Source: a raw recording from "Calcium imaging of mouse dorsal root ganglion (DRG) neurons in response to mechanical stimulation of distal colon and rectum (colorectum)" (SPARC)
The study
The authors harvest mouse colorectum with its spinal nerves and DRGs still attached, stimulate the colorectum mechanically (distension, mucosal shear) and then chemically, and film neurons in ganglia from T12 to S1 to learn which respond and where they lie.

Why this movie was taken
It is one of many routine recordings. It shows the T13 ganglion of a 15.5-week female (saline group), live ex vivo, widefield. VGLUT2 sensory neurons express the calcium indicator GCaMP6f (brighter when calcium rises). The stimulus, read from the file name, is fluid flow along the colorectal lining; onset times are not recorded. Only a small share of a ganglion's neurons serve the colon. Top panel: fluorescence as deposited, reduced in size. Bottom panel: the same field aligned, showing each spot's rise over baseline relative to its surroundings (black none, white 4%), lightly smoothed; it hides field-wide changes, and focus shifts, movement or debris can light it up. Rings or crescents there are probably dust. The 175 frames are given as 0 to 34.8 s, one in 12 of 2100, so brief events can be missed; the record's frame rate does not fit this file. Scale not recorded.

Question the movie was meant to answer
Do any neurons in this ganglion change their calcium signal during mucosal shear, and if so which, where and when?

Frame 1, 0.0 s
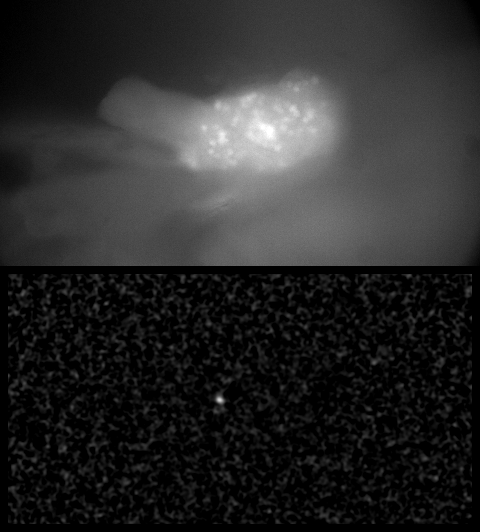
The T13 ganglion holds the cell bodies of sensory neurons, each with one axon that splits, sending a branch to peripheral tissue and another into the spinal cord. In colonic afferents, mechanical force on the nerve endings opens channels and triggers action potentials. When these spikes reach the soma, voltage-gated calcium channels open, and GCaMP6f brightens within a fraction of a second, then dims more slowly as pumps and buffers clear the calcium. Fluid shear along the lining should therefore pick out the few neurons whose endings sense the mucosa; most cells here probably serve skin, muscle or other viscera and should stay quiet.

At the start, the ganglion is almost entirely at rest. Dozens of round somata glow in the ganglion, with a nerve or root leaving at one end, but this steady brightness reflects indicator level, resting calcium and depth, not firing. One soma-sized spot, among a small cluster of bright cells toward the nerve end, already stands above its baseline, by a few percent. This neuron may be spontaneously active, recovering from an earlier burst, or already driven by flow, since the onset is unknown. Elevated calcium in one frame cannot separate these, nor fully exclude a local focus shift; its time course will help.

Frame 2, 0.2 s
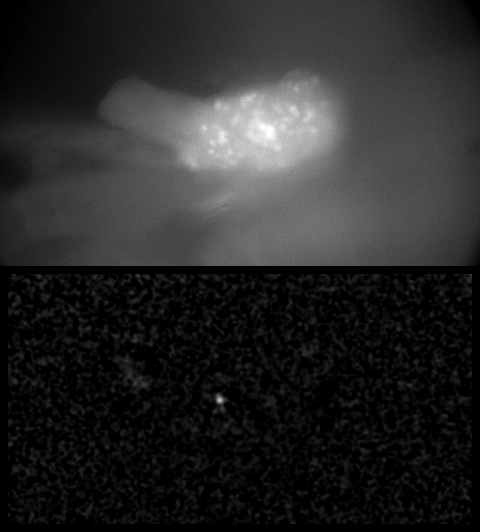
The same neuron in the cluster toward the nerve end still holds its calcium above baseline, and no other soma has clearly joined it. Its signal is about as strong as before, or marginally weaker, a difference too close to frame-to-frame flicker to call a decline. Persistence in the same place makes a single-frame noise spike unlikely, but 0.2 s is too short to distinguish continued firing from slow calcium clearance after an earlier burst, since GCaMP6f in these somata usually needs 1 to 2 s to return to baseline (PMC6513768).

A very faint, diffuse patch now appears over the nerve or root stump. It has no soma-like outline, and it is part of an arc that recurs at that spot in other recordings of this ganglion under different stimuli. It is therefore more likely an optical or mechanical flicker than activity in axons, whose calcium signals would be hard to resolve here. If fluid flow has begun, it has not yet visibly recruited other neurons in this ganglion.

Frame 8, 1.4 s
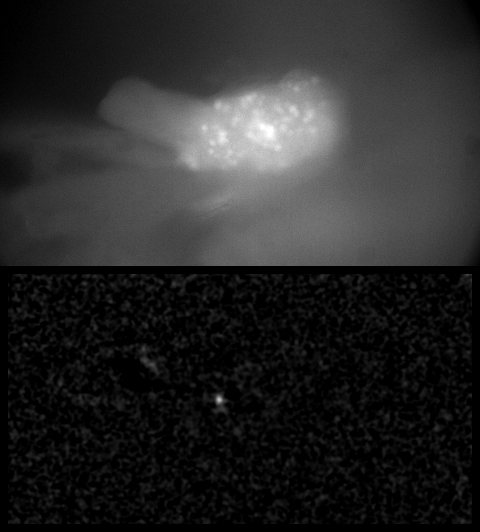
The one active neuron, in the cluster toward the nerve end, holds its calcium almost level for another 1.2 s, with no clear step up or down. GCaMP6f in a soma that had just finished a brief burst would usually have begun to dim over this time, so this plateau slightly favours continued firing that keeps calcium entry matched to clearance. Slow clearance from a large earlier load remains possible, particularly as the frame timing is uncertain. Without a visible onset, the signal cannot be tied to shear.

The nerve or root stump is probably not signalling: its faint patch fades by about 0.8 s, then returns at 1.4 s as a bright streak beside a darkened area. The pair lies inside the stump rather than at its edge, and the ganglion meanwhile stays in place to within about a hundredth of a soma's width. That fits a flickering mark or local disturbance in the light path better than flow tugging on the tissue. No other soma has clearly joined in.

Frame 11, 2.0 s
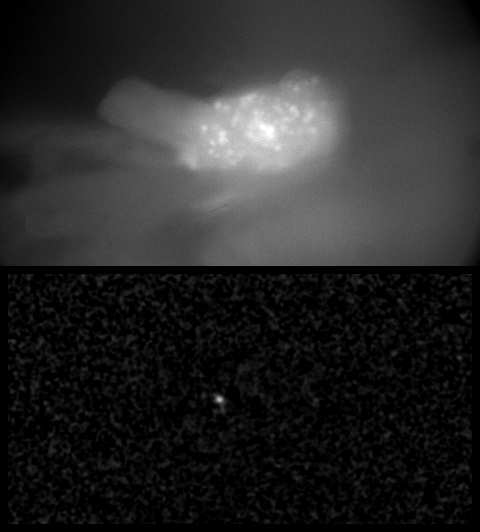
The single active neuron near the nerve end still holds its calcium above baseline, about as high at 2.0 s as at 1.4 s, while every other soma stays within the background flicker. A plateau now lasting 2 s fits steady firing, with calcium entering at each spike about as fast as pumps remove it, better than recovery from a short burst. Very slow clearance would look the same until the signal changes.

The bright and dark pair over the nerve or root stump lasts to 1.6 s and is almost gone by 1.8 s. Calcium in a bundle of axons would be unlikely to clear so abruptly, so this is probably a flicker in the light path or drifting debris rather than a nerve signal. The ganglion does not shift with it, and the neuron's signal does not follow it, so the neuron's brightness has another source. Neither event marks a shear onset.

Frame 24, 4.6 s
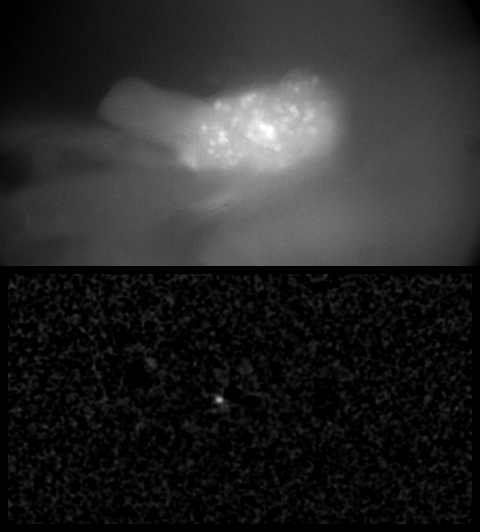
The one active neuron near the nerve end has now kept its calcium raised for more than 4 s, with no clear rise or decay since 2.0 s. Ordinary clearance after a brief burst should have dimmed it by now, so recovery from a short burst looks less likely and steady firing more so. The lack of visible transients does not count against spikes, because single spikes in these somata already blur together by about 8 Hz (PMC6513768) and are sampled here only every 0.2 s. A stable calcium elevation without spikes would look the same. The elevation itself is probably real: the soma stands out 2.5 to 5% more from its surroundings than in three other recordings of this ganglion.

The dark patch right beside it is another soma at its quiet level, not tissue sliding, since the ganglion holds its position. No other neuron is convincingly recruited. A faint haze over somata near the ganglion's edge comes and goes without cell-like outlines. So far nothing looks like a shear-evoked response, though flow may not have started.

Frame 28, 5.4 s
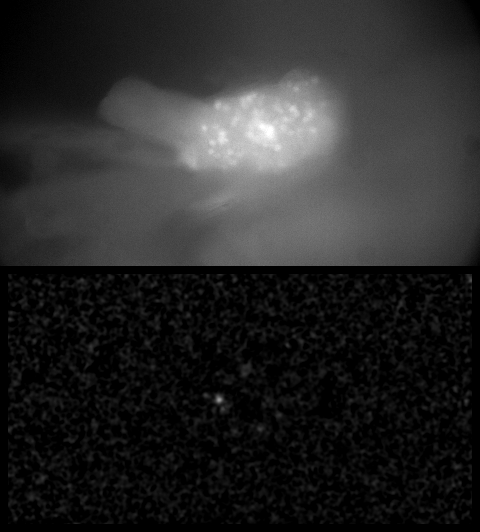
The whole ganglion is nudged at 5.0 s, and within half a second calcium starts to change in several somata. The displacement is tiny, about a hundredth of a soma's width, but abrupt. In other recordings of this ganglion the tissue also jumps at about 5 s, at the first pressure step in two distension runs and in a second shear run, so this could be flow starting. That timing is an inference, not a recorded onset.

Just after it, the neuron in the cluster toward the nerve end, raised for over 5 s, begins to slip, and the darkened soma beside it starts to brighten. A small compact spot near one edge of the ganglion flashes at 5.2 to 5.4 s, probably one soma's brief calcium rise; a broader haze near the opposite edge is less convincing. So small a shift should change a soma's brightness by only about 0.1%, and distension moves this tissue roughly ten times as far without lighting these cluster cells. Movement is therefore a poor explanation, but changes this weak are not yet a shear response.

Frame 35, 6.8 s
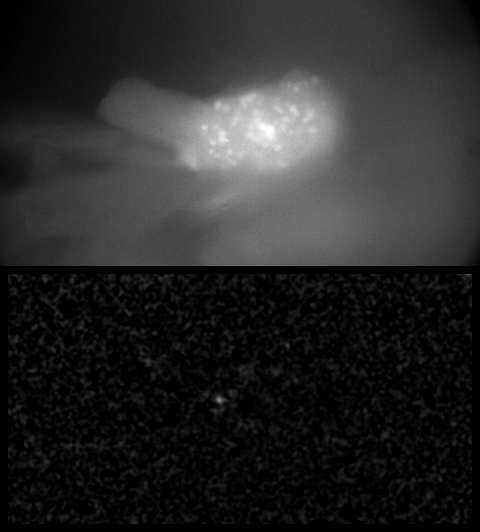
A second neuron, beside the first in the cluster toward the nerve end, has now raised its calcium by about 2% above its quiet level. It steps up by 5.6 s and holds to 6.8 s, faint but lasting, as a low rate of spiking would produce. The first neuron stays raised but keeps drifting down, so clearance is beginning to outpace entry there, as when firing slows.

Two somata in the half of the ganglion away from the nerve fire briefly. One, near an edge, rises at 6.0 s, peaks at 6.2 s and is weakening by 6.8 s; a smaller one, closer to the edge, stands out at 6.2 to 6.6 s. Both are weak, but they are compact, and the same two sites flash in other recordings of this ganglion during shear and distension. They are therefore probably neurons with ongoing activity whatever the stimulus. Several small changes within about 1.5 s of the nudge at 5.0 s could reflect flow reaching the lining, or the chance overlap of cells that fire anyway.

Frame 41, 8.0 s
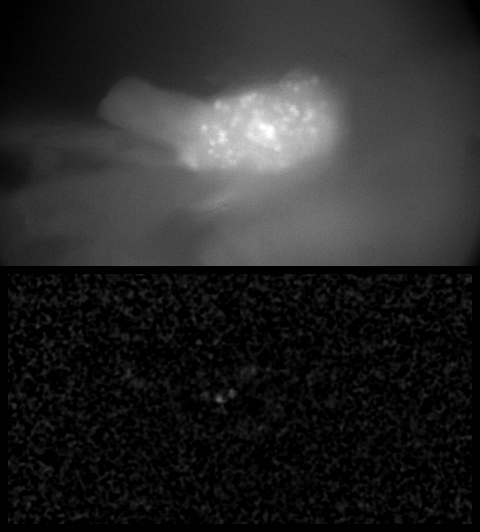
The second neuron, just beside the first on the side toward the middle of the ganglion, raises its calcium further. Its signal, about 2% above its quiet level since 5.6 s, climbs to about 3.5% by 8.0 s and becomes a compact spot nearly as bright as its neighbour. So gradual a climb fits calcium building up over repeated spikes better than one synchronized burst.

The first neuron stays elevated but is clearly dimmer than at 5.4 s, a slow decline that fits slowing fire. One soma rising while its neighbour falls could in principle come from a focus shift. Far larger displacements of this ganglion during distension produce no such signal in either cell, though, so opposite changes in firing are likelier. The paired bright and dark patches over the nerve or root stump return at 7.4 to 7.6 s without altering either soma. Two neighbours changing in opposite directions do not amount to a shear response.

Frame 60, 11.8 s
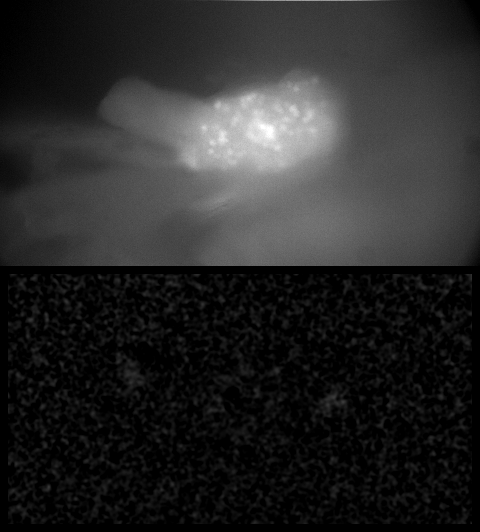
A third neuron, in the half of the ganglion away from the nerve, near one edge, now shows the clearest calcium transient so far. It is the cell that rose weakly at 6.2 s. It is just detectable at 9.2 s, peaks at 10.0 s at almost 4% above rest, has halved by about 11.2 s and is faint at 11.8 s. A climb over about a second followed by a slower fall is what a short burst of spikes should produce: calcium entry through voltage-gated channels, then clearance. Two weaker spots near opposite edges, at 10.0 and 10.4 s, sit where brief flashes occurred earlier, so they are probably cells firing again.

The first neuron dims to about a quarter of its starting elevation by 11 s but is not fully at rest; so steady a decline argues against a fixed baseline offset. The second falls back by about 10 s, ending a small rise that lasted some 4 s. Repeated firing at separate places and times could be shear-evoked or spontaneous.

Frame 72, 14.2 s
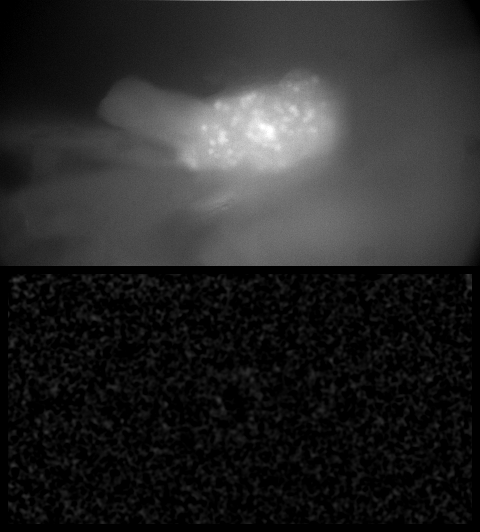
The ganglion falls back to near rest. The third neuron, away from the nerve, finishes clearing the calcium of its 10 s burst by about 13.2 s, roughly 3 s after the peak, and does not fire again visibly before 14.2 s. It has now fired twice, weakly at 6.2 s and strongly at 10.0 s, which fits intermittent firing better than a single response to flow turning on. The small soma closer to the same edge flashes again at about 13.4 s, another sign of ongoing activity.

The diffuse patch at the far end fades by about 13.4 s and the one over the nerve or root stump by 13.8 s. Neither has a soma outline.

In the cluster toward the nerve end, the first neuron keeps a small calcium elevation, 1.5 to 2% above its lowest level, and slightly stronger from 12.6 s. The darkened area beside it is the second neuron, back near its quiet level after its earlier rise. Low-rate spiking in the first is likelier than a local shift, since the ganglion holds its position.

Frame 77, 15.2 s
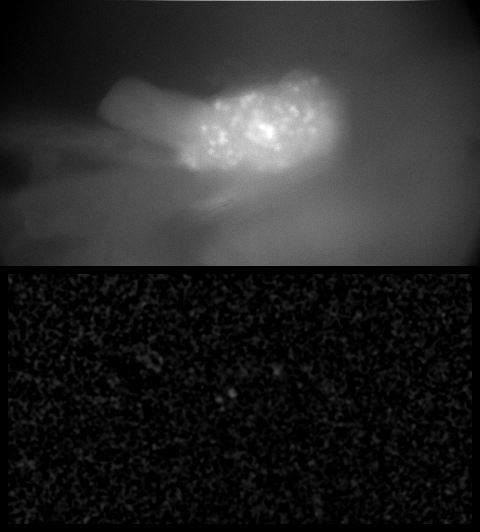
Two somata raise their calcium in succession, ending the quiet spell. The third neuron, in the half of the ganglion away from the nerve, fires again: the signal comes from the same spot as at 6.2 and 10.0 s, stands out at 14.4 s, is brightest at 14.6 to 14.8 s and is fading by 15.2 s. This rise within half a second and slower fall fit a short burst of spikes. Bursts at intervals of about 4 to 5 s suggest ongoing intermittent firing.

In the cluster toward the nerve end, the first neuron keeps its small remaining elevation. Beside it, on the side toward the middle of the ganglion, the second neuron starts a new rise just before 15.0 s and is a compact spot by 15.2 s, about 3% above its quiet level. So abrupt a rise fits calcium entering with spikes, and no shift of the ganglion accompanies it. Staggered events are not evidence of shear drive.

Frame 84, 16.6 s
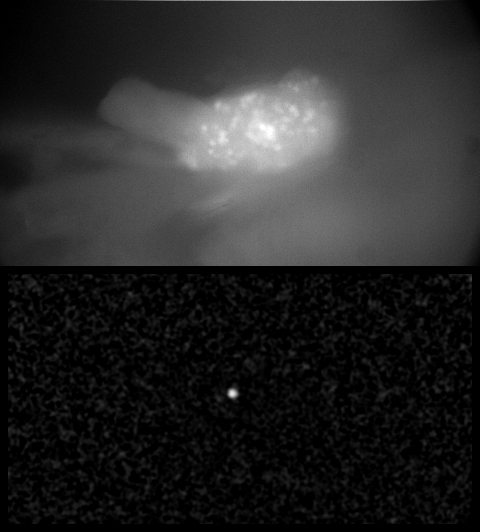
The second neuron, beside the first in the cluster toward the nerve end, now makes the strongest calcium response so far. Its fluorescence climbs frame by frame from about 3% above its quiet level at 15.2 s to about 7% at 16.0 s, then stays there through 16.6 s. A single spike would usually bring GCaMP6f to its peak faster, so this climb fits a train of spikes, each adding calcium before the last is cleared, and the plateau suggests entry still roughly matches removal.

The ganglion does not shift, and the soma stays compact and bright while the faint patch over the stump comes and goes. The first neuron's small elevation weakens as its neighbour rises, so the two are not driven together, and the third neuron's latest burst has nearly cleared. This neuron is a candidate for shear drive, but its big rise comes some 10 s after the nudge at 5.0 s, and mucosal afferents are rare in the splanchnic supply that T13 belongs to, about 4% of its mechanosensitive fibres (PMC6288476). Spontaneous firing is as plausible.

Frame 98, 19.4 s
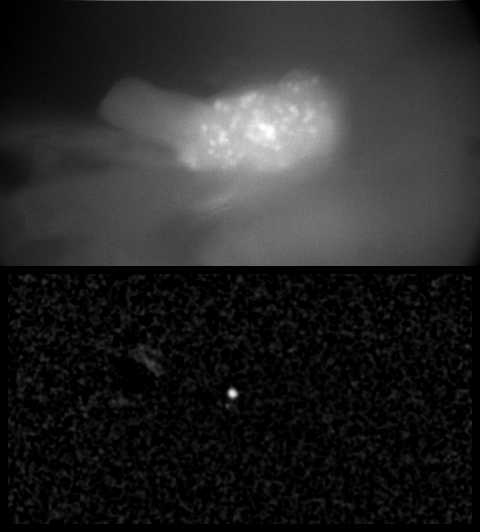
The second neuron, in the cluster toward the nerve end, keeps its calcium near its peak throughout this interval, so its plateau has now lasted over 3 s. A soma that had stopped firing at 16 s would usually have begun to dim, so continued spiking that keeps calcium entry matched to removal is the likeliest explanation. Slow clearance of a large load is less likely but possible, and single spikes are not resolved. Movement explains it poorly: the paired bright and dark patches over the stump appear at 17.0 s, vanish, and return at 19.4 s, while the soma holds steady.

Right beside it, a small spot emerges at about 18.4 s and persists faintly to 19.4 s. It could be another neuron beginning to load calcium, but it is too weak to count yet. Elsewhere the ganglion stays quiet. Such sustained activity would suit an afferent that adapts slowly to continuing shear, or one firing spontaneously; only the missing flow onset could separate them.

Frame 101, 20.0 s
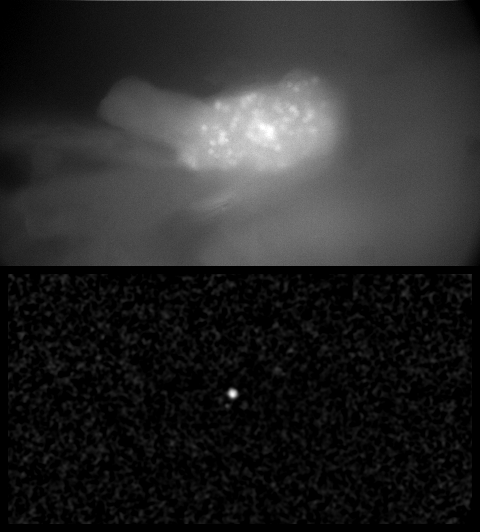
The second neuron, in the cluster toward the nerve end, keeps its calcium raised without visible decline, so its plateau now lasts about 4 s. Its fluorescence, which is not saturated, stays a little over 7% above its quiet level, so calcium entry still roughly balances removal, most likely through continued spiking. A flat level does not prove a constant firing rate, since individual spikes are not resolved.

The paired patches over the stump persist to 19.6 s and are gone by 19.8 s, while this soma stays equally bright and compact. Its signal does not depend on that disturbance.

The small spot beside it survives at 20.0 s but has not strengthened. A neuron firing steadily at a low rate could look like this. Two fainter rises have begun by 20.0 s. One lies beside the second neuron, toward the middle of the ganglion. The other sits on the third neuron, away from the nerve, which is probably starting another of its bursts. Both are still close to flicker.

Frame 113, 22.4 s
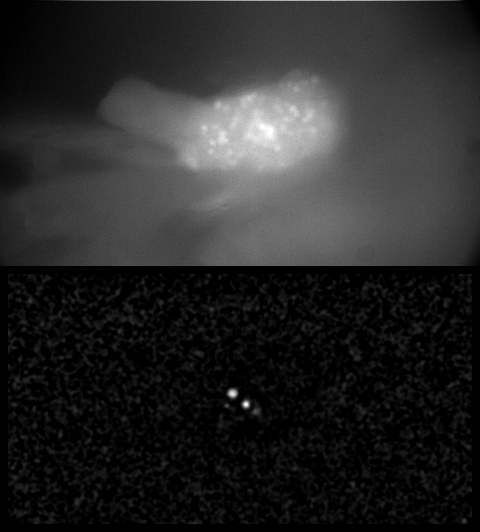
A fourth neuron now loads with calcium, beside the second on the side toward the middle of the ganglion. Already faint at 20.0 s, it is clear by 21.2 s and by 21.6 s a compact soma more than 6% above its quiet level, where it holds to 22.4 s. A climb over about 1.5 to 2 s again suggests a spike train adding calcium faster than pumps remove it. The second neuron stays high, now for over 6 s, with at most slight dimming at 22.4 s, and the ganglion does not shift as the fourth rises, so movement is unlikely.

The third neuron, away from the nerve, fires another small burst, peaking near 20.4 s and gone by about 22 s. It keeps its own intermittent schedule while the cluster changes.

Two neighbours raised together could share a drive, but their large rises start some 5 s apart, which suggests different thresholds, independent firing or, more speculatively, cross-excitation between adjacent somata. A faint patch beyond the fourth neuron at 22.4 s needs confirmation.

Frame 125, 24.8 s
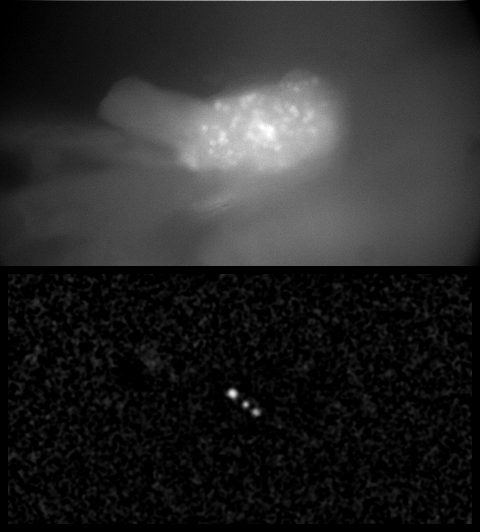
A fifth neuron now fires in discrete bursts, next to the fourth on its far side from the second. The patch at 22.4 s was its start: calcium rises to a peak near 23.2 s, more than 4% above rest, falls to roughly a quarter of that by 24.4 s, then jumps again by 24.8 s. Each quick rise fits a short run of spikes, with partial clearance between them.

The fourth neuron dims gradually after 23.0 s and is clearly lower by 24.8 s, as when firing slows. The second stays high, now for almost 9 s. Three neighbours following different time courses make a shared focus change unlikely. Their large rises start in order along the row, which could reflect spread between neighbouring somata, but separate firing, or endings sensing flow differently, explains it as well.

Two small somata elsewhere also light up. One near an edge in the half away from the nerve, seen flashing before, fires at 22.8 s; another near the opposite edge rises at 22.6 to 22.8 s and fades over about 2 s.

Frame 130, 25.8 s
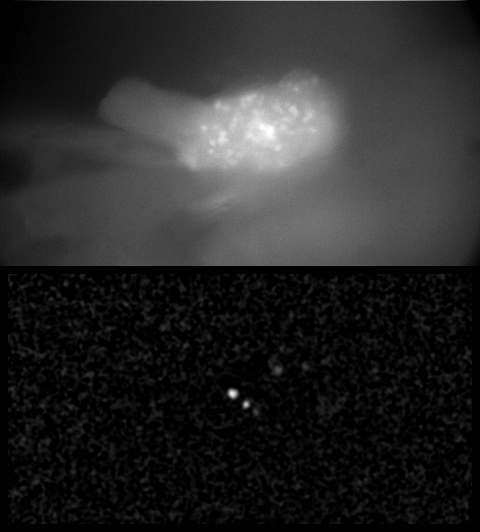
The fifth neuron completes its second burst. Its calcium peaks at about 25.0 s, then falls over 0.8 s to about a third of the peak, as expected when spiking stops and pumps clear the load. The second neuron stays high, now for nearly 10 s. The fourth reaches its low point near 25.2 s and turns up again by 25.8 s, which suggests renewed spiking. Neither follows the fifth's fall, so the three are not firing in step.

The third neuron, away from the nerve, bursts again: the spot that appears at 25.4 s and peaks at 25.6 s lies where its earlier transients did. It fires on its own schedule, about 5 s after its last burst, with no relation to the row. A fainter soma further from the nerve brightens by 25.8 s and could be starting to load calcium. The ganglion shifts slightly sideways in this interval, by about a hundredth of a soma's width, too little to make a transient of this size.

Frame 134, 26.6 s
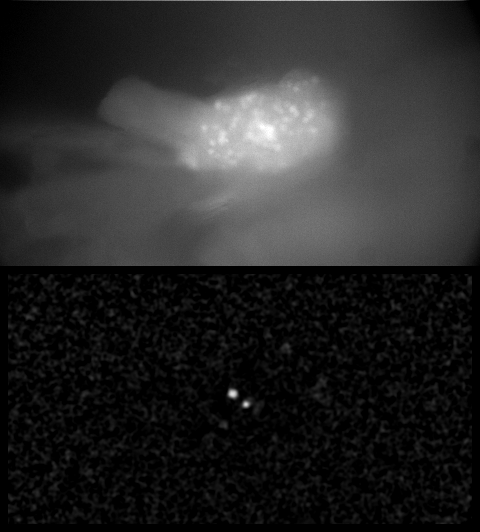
The second and fourth neurons keep their calcium raised while the fifth returns almost to rest. The second has now held its plateau for over 10 s, so spiking probably continues. The fourth brightens further than at 25.8 s, so its earlier fall has reversed; renewed or faster firing would explain that, since clearance alone would have dimmed it. The fifth leaves only a blurred haze and does not burst a third time, so its two bursts remain isolated events.

Away from the nerve, the third neuron's latest burst decays to near background by 26.6 s, a normal clearance time for a short run of spikes. The small soma closer to the same edge, which has flashed several times before, fires once more at about 26.4 s. Another faint spot appears from 26.2 s on the nerve side of the row, near the other edge, and is slightly clearer at 26.6 s, but it is too weak to count. Activity is strongest among a few neighbours, with scattered cells firing briefly elsewhere, and still cannot be tied to shear.

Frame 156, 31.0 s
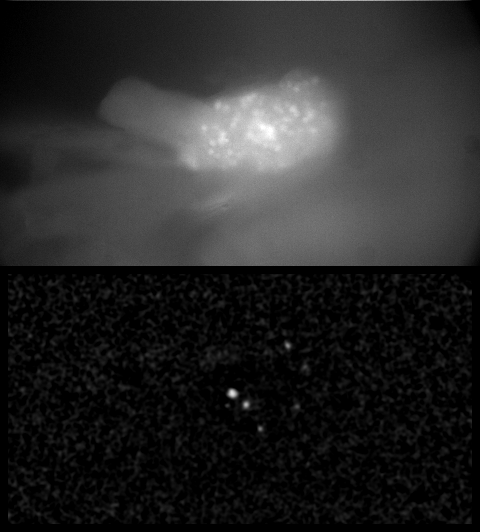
The second neuron, in the cluster toward the nerve end, holds its calcium about 7% above its quiet level, extending its plateau to about 15 s, which fits sustained firing far better than slow clearance. The fourth climbs to a second peak near 27.2 s, then declines slowly to about two thirds of that by 31.0 s, as if its firing has slowed while its neighbour's has not. The fifth does not burst again.

A sixth soma fires beyond the fourth, near the ganglion's edge, at the spot that flashed at 5.2 and 10.0 s. It rises from 27.2 s, peaks near 28.6 s, weakens by 29.4 s and peaks again near 30.6 s, suggesting two runs of spikes with clearance between them.

In the half away from the nerve, one soma builds up in steps from about 28 s to a peak near 30.2 s and has weakened by 31.0 s, when the small soma closer to the edge flashes strongly again. More cells are active than earlier, but their timing is staggered and several fired before, so this does not establish shear drive.

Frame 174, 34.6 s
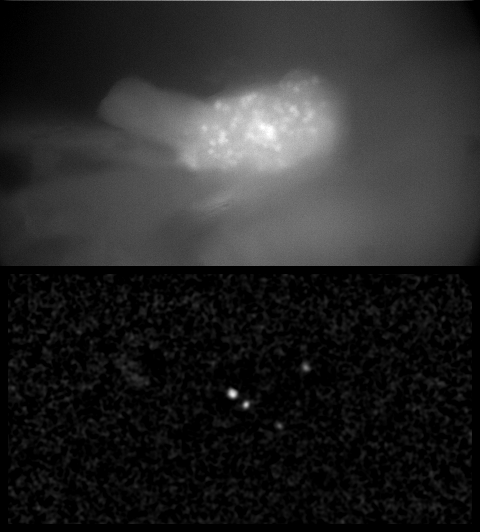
A neuron in the half of the ganglion away from the nerve now keeps its calcium raised, the first sustained signal outside the cluster. It is the cell that peaked at 30.2 s: after a dip near 31.2 s it climbs by 32.2 s to 3.5 to 4.5% above rest and holds, with slight dimming, to 34.6 s. A level kept for over 2 s suggests repeated spiking more than one burst.

The second neuron stays high, a plateau of over 18 s. The fourth dips near 32.2 s, recovers near 33.0 s and dips again by 34.2 s, so its firing probably waxes and wanes. The sixth clears, then flashes weakly at 33.6 s. Around 32.2 to 32.4 s, three other small somata flash briefly, and the third neuron bursts again at 33.4 s. Near the ganglion's edge, the soma last raised near 23 s rises again from 34.0 s.

Activity is therefore scattered and repetitive, with the second neuron the largest and most sustained. Without a flow onset, spontaneous firing remains possible for all of them.

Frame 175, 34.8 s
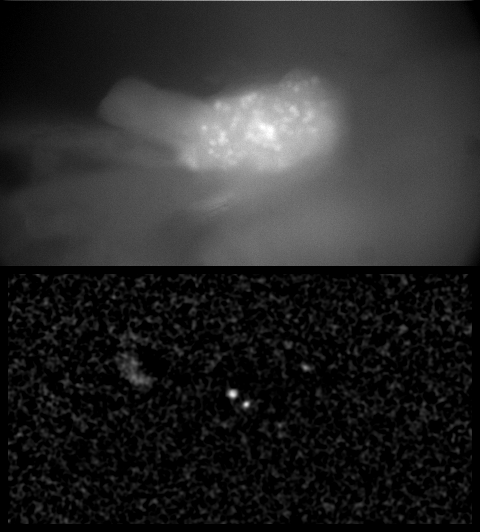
The second and fourth neurons, side by side in the cluster toward the nerve end, still hold their calcium high as the movie ends, so entry probably still balances removal through continued spiking. The second does not change while the bright and dark pair over the stump strengthens; the fourth edges upward. The soma near the ganglion's edge that rose from 34.0 s is still raised at 34.8 s, though harder to see because background flicker is stronger in this frame. The sustained neuron away from the nerve is little changed.

Several neurons changed their calcium, at staggered times and most strongly in one cluster. The second and fourth are the clearest, but they are weak candidates for shear-sensing afferents: neither lights up in two other shear recordings of this ganglion, and mucosal afferents are usually silent at rest and answer stroking with a brief burst (PMC6288476), not an 18 s plateau. Several scattered cells fire during distension too, so their activity is probably ongoing. Showing shear drive would need the flow times and repeated trials.

